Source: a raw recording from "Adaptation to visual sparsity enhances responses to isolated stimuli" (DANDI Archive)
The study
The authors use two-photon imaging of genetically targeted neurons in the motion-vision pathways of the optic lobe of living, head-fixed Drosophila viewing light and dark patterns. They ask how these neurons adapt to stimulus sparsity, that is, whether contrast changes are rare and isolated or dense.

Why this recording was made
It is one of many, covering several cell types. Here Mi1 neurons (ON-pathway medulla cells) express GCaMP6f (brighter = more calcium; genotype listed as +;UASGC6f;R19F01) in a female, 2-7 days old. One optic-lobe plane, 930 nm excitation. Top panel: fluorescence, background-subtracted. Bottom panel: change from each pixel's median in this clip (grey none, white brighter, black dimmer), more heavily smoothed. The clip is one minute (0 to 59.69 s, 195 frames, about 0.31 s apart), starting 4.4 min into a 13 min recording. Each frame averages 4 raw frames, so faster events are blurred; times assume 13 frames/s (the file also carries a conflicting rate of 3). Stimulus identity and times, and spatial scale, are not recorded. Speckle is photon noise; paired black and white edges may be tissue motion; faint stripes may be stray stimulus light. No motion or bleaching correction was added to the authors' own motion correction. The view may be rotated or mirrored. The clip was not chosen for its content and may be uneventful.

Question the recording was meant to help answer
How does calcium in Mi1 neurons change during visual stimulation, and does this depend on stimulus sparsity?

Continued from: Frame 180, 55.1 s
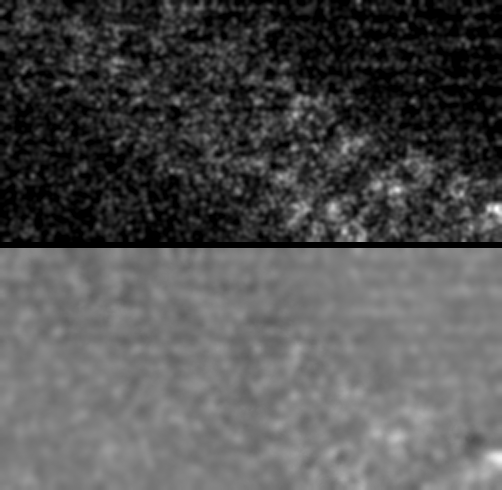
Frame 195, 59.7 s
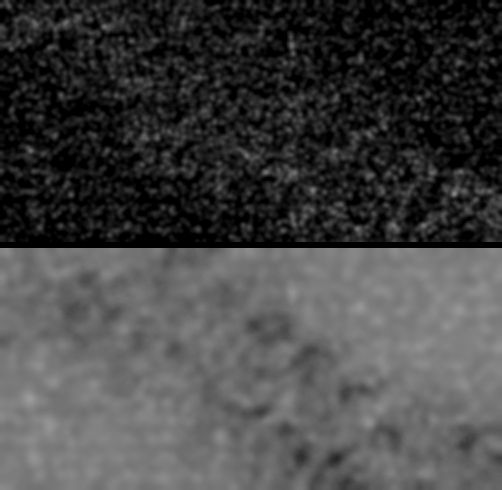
Mi1 neurons give one last, weak response toward the leading end, then fall into another broad quiet phase. After calcium slightly below median at 56.0-56.3 s, GCaMP6f rises at 56.6-56.9 s in compact lower-edge spots and toward the leading end, and is modestly raised at 57.2 s, while the late-cluster half stays at or below median. A light increment favouring those columns could do this. The edge site is bright by 56.9 s, in step with its neighbours, so it too probably belongs to the response.

The belt begins to fall at 57.5 s, nearly all of it is below median by 58.2 s, and it remains low through 59.7 s. Two spots that were bright at 56.6 s are now among the deepest dips, in the same places, which fits lost drive better than sideways movement. The belt reaches almost the same fluorescence as in the pauses at 8.9, 16.0 and 24.6 s, so there is little bleaching and the floor is a reproducible undriven level. L1's inhibition has probably returned. Without the stimulus record, these responses and pauses cannot show whether Mi1 adapts to sparsity.

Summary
Mi1 neurons relay brightness increases point by point. From other work, light reduces L1's glutamatergic inhibition, with GABA-gated channels also contributing (PMC6845231), and depolarized Mi1 cells take up calcium and excite T4. Here Mi1 calcium alternated between belt-wide rises and a reproducible floor. Three coordinated responses began near 1.2, 4.3 and 9.2-9.5 s, the second the largest of the minute, with a low phase from 6.8 to 8.9 s. The longest pause, about 11.7-16.6 s, ended in four transients peaking at 17.2, 19.1, 20.3 and 22.2 s, the first two about equal and the last two smaller. From 25.2 to 40.3 s calcium swung every one to two seconds without returning to the floor, ending with peaks at 38.5, 39.1 and 40.0 s. Over the same 15 s, fine stripes in unlabelled tissue gave way to broad flickering bands, probably stray light from a different stimulus. Later responses were mostly local and differed between neighbouring columns, with broader rises at 43.1-44.3 and 48.9 s. A final quiet phase ran from 58.2 to 59.7 s at nearly the same floor, so bleaching was small. Light changes acting through L1 are the likely cause; adaptation and plane shifts may also have shaped the signal.

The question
This movie answers the question partly at best. Mi1 calcium clearly changes: GCaMP6f rises together across many columns at 1.2, 5.2 and 9.5 s and falls to a common floor at 8.9, 16.0 and 59.7 s. A stimulus link is supported indirectly, because calcium left its floor at 25.2 s and dropped at 40.6 s as the probable stray light changed pattern, but stimulus times are missing. Dependence on sparsity is not answered. The two responses after the long pause (17.2 and 19.1 s) exceeded the next two, which would fit recovery followed by adaptation. Against a simple decline, the second response (5.5 s) exceeded the first, and peaks grew during the rapid series to 36.3 and 40.0 s. During the busiest stretch calcium was held above its floor and most swings were smaller, as either overlapping responses or reduced gain would give. Stimulus strength is unknown, so none of this demonstrates adaptation.

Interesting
1. Mi1 calcium falls to nearly the same floor in four separate quiet phases, yet never does so between 25.2 and 57.5 s. Stripes, if stray display light, persisted through the long pause, so the floor probably reflects an unchanging scene rather than darkness. The floor is clear; its cause is only moderately sure. Steps between steady grey, dark and flicker would test it.

2. Neighbouring columns respond at different moments: the edge site at 41.2-44.0 s, the leading site at 44.3-44.9 s, the late cluster at 45.8 s and the upper-margin site at 47.4 and 50.2-51.4 s. This may be local retinotopic drive. Confidence is moderate, since sideways shift is small but depth shifts cannot be excluded. Receptive-field mapping with volumetric imaging would separate these.

3. The leading site surges at 44.3 s while surrounding arbors lose calcium, then is low at 47.4 s when its neighbours respond. Its lobed outline matches earlier responses, so it is the same arbor. Strong local drive followed by reduced responsiveness is possible, but confidence is low. Repeated local flashes with a second-colour structural marker would decide.

